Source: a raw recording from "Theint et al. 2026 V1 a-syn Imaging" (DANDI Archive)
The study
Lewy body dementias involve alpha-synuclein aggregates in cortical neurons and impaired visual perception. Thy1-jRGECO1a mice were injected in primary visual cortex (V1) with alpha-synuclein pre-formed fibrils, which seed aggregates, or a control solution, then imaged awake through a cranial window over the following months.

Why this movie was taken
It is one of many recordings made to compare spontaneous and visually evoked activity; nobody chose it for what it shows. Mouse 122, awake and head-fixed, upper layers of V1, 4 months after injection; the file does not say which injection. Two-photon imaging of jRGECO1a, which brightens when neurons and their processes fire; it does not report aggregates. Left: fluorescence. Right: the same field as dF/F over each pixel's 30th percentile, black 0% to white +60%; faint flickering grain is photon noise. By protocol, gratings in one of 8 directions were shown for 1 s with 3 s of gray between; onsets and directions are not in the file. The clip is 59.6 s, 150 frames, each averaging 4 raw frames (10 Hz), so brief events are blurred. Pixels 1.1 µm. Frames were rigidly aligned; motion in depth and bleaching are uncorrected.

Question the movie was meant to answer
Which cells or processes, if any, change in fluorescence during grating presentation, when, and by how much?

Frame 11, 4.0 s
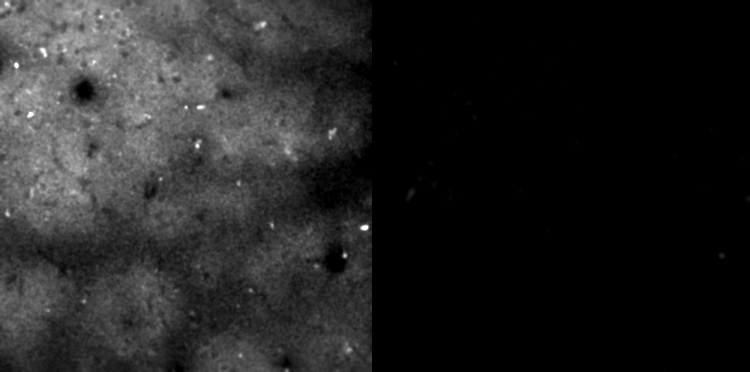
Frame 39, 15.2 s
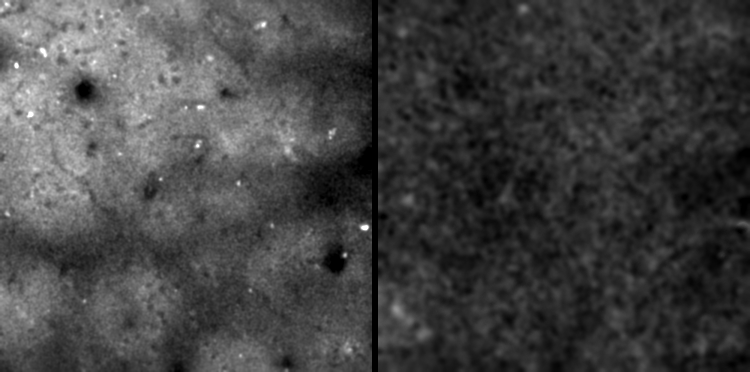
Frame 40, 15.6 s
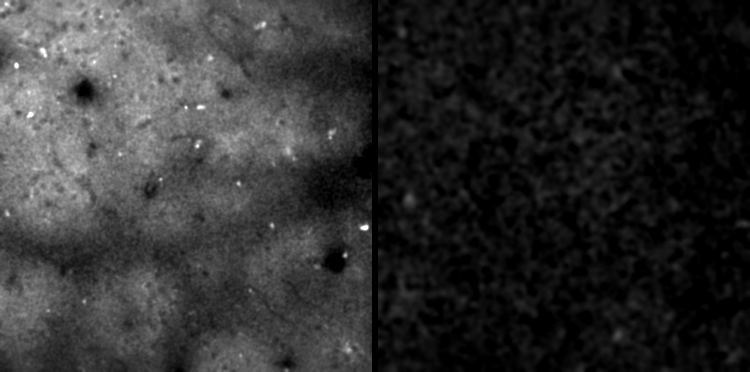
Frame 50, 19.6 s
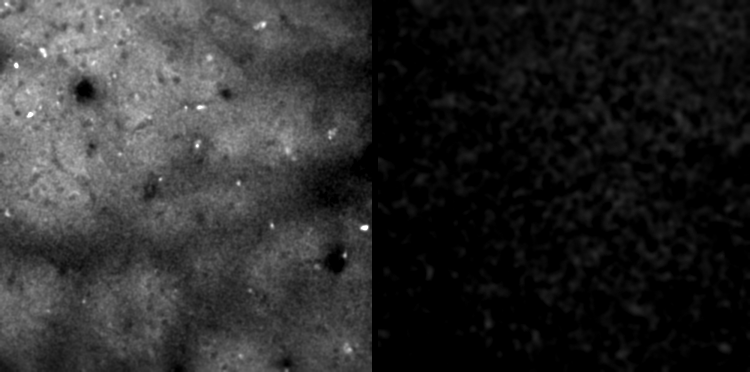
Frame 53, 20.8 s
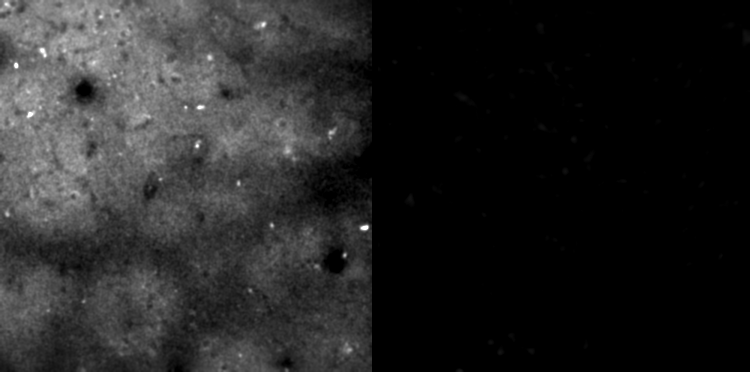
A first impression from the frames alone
Neuropil climbs slowly, then loses signal abruptly on a 4 s cycle; the fall is the time-locked event. Seen: the field goes dark at 3.6-4.0, 11.6, 23.6, 43.6, 47.6, 51.6-52.0 and 59.6 s, and the kymograph shows vertical bands ending on this schedule. My measurements in the notes give a downward step in all 15 cycles, averaging 6.6 points in 0.4 s. Background: gratings repeat every 4 s. Inference: an ordinary evoked response would make the rise the locked edge. A locked fall suggests gratings cut off ongoing activity at onset, although loss of drive at offset is still possible. Black-screen clips described in the summary lacked the rhythm, which supports a stimulus link.

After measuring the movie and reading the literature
Visual cortex glow climbs, then drops every 4 s
In one film of a mouse watching moving stripes every 4 seconds, the calcium glow of the whole imaged patch of visual cortex crept up over about 3 seconds and then fell sharply at the same point of all 15 cycles; without logged stripe times we cannot say whether the stripes' appearance or their disappearance caused the fall, though a second film of the same animal leans towards disappearance.

Which grating edge causes the fall cannot be tested here: the file holds no onset times, and a direct search for an evoked bump before the fall was null.

What is seen is firm. The neuropil repeats at 4.000 s, and the step into every tenth frame is downward in 15 of 15 cycles, averaging -6.6% in 0.4 s, or -7.0% using the median pixel. Of 8100 sampled pixels, 8089 share the phase. No upward step is comparably locked, over one frame or two. Two of two black-screen clips, processed alike, lack the rhythm, though an injected response is recovered in them. Single cycles are irregular: the drop ranges from -2.6 to 14.2 points.

It is probably calcium. Bright puncta, likely lysosomal indicator, keep their excess brightness while their surroundings fall 6%. That control is less clean in two other movies. The change scales with brightness, but a partial additive contribution and a small focus effect are not excluded in this movie. The fall is within the indicator's published decay.

The first reader read the fall as gratings cutting off ongoing activity at onset. A second recording of the same mouse leans the other way. Its waveform matches (r = 0.97, interval 0.77-0.98), and it shows a rise, with a burst of local transients, followed 0.8-1.2 s later by the fall; both occur in 13 of 15 cycles. That spacing fits a 1 s grating: a response, its end, a dip, then recovery as the ramp. Another mouse also rises and then falls, without the ramp; a third has no clear cycle.

Several results count against this. In main the rise is not locked, rise and fall above 2% occur together in only 7 of 15 cycles, the fitted bump includes zero in both recordings, and the ramp is nearly straight rather than decelerating. If the recordings were all started in step with the stimulus, which is undocumented, the fall in main would lie near the rises in the others. I therefore give offset about 50%, onset suppression about 28%, and late suppression during the grating about 12%.

The source paper could not be opened. The nearest known result is stimulus-inhibited neurons that ramp through gray, in higher visual and parietal cortex; field-wide visual activation then depression is also published. What is left is a field-wide version in V1 neuropil, in one mouse and two recordings. The injection group is unknown, so nothing here bears on alpha-synuclein.

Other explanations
1) Onset suppression: the grating cuts off activity that ramps up under gray (first reader). About 28%. FOR: only the fall is locked in main; the ramp needs no evoked bump; stimulus-inhibited ramp-up cells are published (PMC13496207). If all recordings started in step with the stimulus, the fall in main (raw frames about 37-40 modulo 40) lies near the rises in rec_16235714 (2-5), rec_16236314 (0-3) and a single rise in rec_16236154 (36-39; +4.5%, 12/15 up, p = 0.004 but not in two-frame steps, p = 0.27) (synchrony unverified). AGAINST: needs opposite-sign onset responses in two recordings of one mouse with near-identical waveforms; no burst of local transients at the fall.
2) Suppression late in the grating after a transient response. About 12%; cannot be told from offset at 0.4 s bins.
3) Laser/gain, focus or stimulus-locked flinch. About 4%: puncta excess steady in main, but less clean in the two other locked movies, and image similarity covaries with brightness.
4) Screen light leaking into the detector. About 2% as the main cause: change scales with brightness; a 3 s ramp is not a screen waveform; a partial additive part is possible in main.
5) Haemodynamic absorption may add to the slow recovery; too slow for a 0.4 s fall (established knowledge). Not tested. With other causes, about 3%.
6) Chance: below 1%.

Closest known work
Nearest: PMC13496207 (passages read). Awake mice passively receiving repeated gratings plus tones; somata fall into stimulus-activated and stimulus-inhibited classes, the latter ramping up through gray, explained as relaxation from stimulus-evoked activity. Same: ramp in gray, time-locked inhibition. Differs: single cells in the medial higher visual area (PM) and parietal cortex, GCaMP8f, 0.2 s audiovisual stimuli. Left as new: a field-wide sawtooth in jRGECO1a neuropil of V1, in one mouse.
PMC11002944 (passages read): Thy1-GCaMP6s, head-fixed; visually evoked activation and depression of similar magnitude over almost the whole field, with transients at onset and offset. Differs: 10 s flickering LED, slower dynamics.
PMC10849505 (passages read): V1 L2/3 somata ramping up to the end of gray, present before training; neuropil subtracted.
PMC5519560 (passages read): V1 neuropil responds strongly and coherently to 0.5-0.6 s gratings; I found no post-stimulus dip or ramp in the passages read.
PMC6181368 and PMC4846379 (passages read): Thy1-jRGECO1a half-decay 110-180 ms; jRGECO1a collects in lysosomal puncta with reduced calcium responses, the basis of the puncta control.

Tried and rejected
Field-subtracted, cross-validated local sites to time onset in main: too few (0.74% of pixels against 0.38 +/- 0.19% under the null). Local onset counts from dF/F minus the field median were distorted by the field step; redone with a local-contrast filter. Raw-frame alignment between recordings was tried to infer onset: synchrony undocumented, and it conflicts with the waveform match. Exponential deconvolution did not turn the ramp into a step. Fitting a 1 s evoked bump before the fall: interval includes zero in both movies of this mouse. The first script failed for a missing module; one search was refused at the limit.

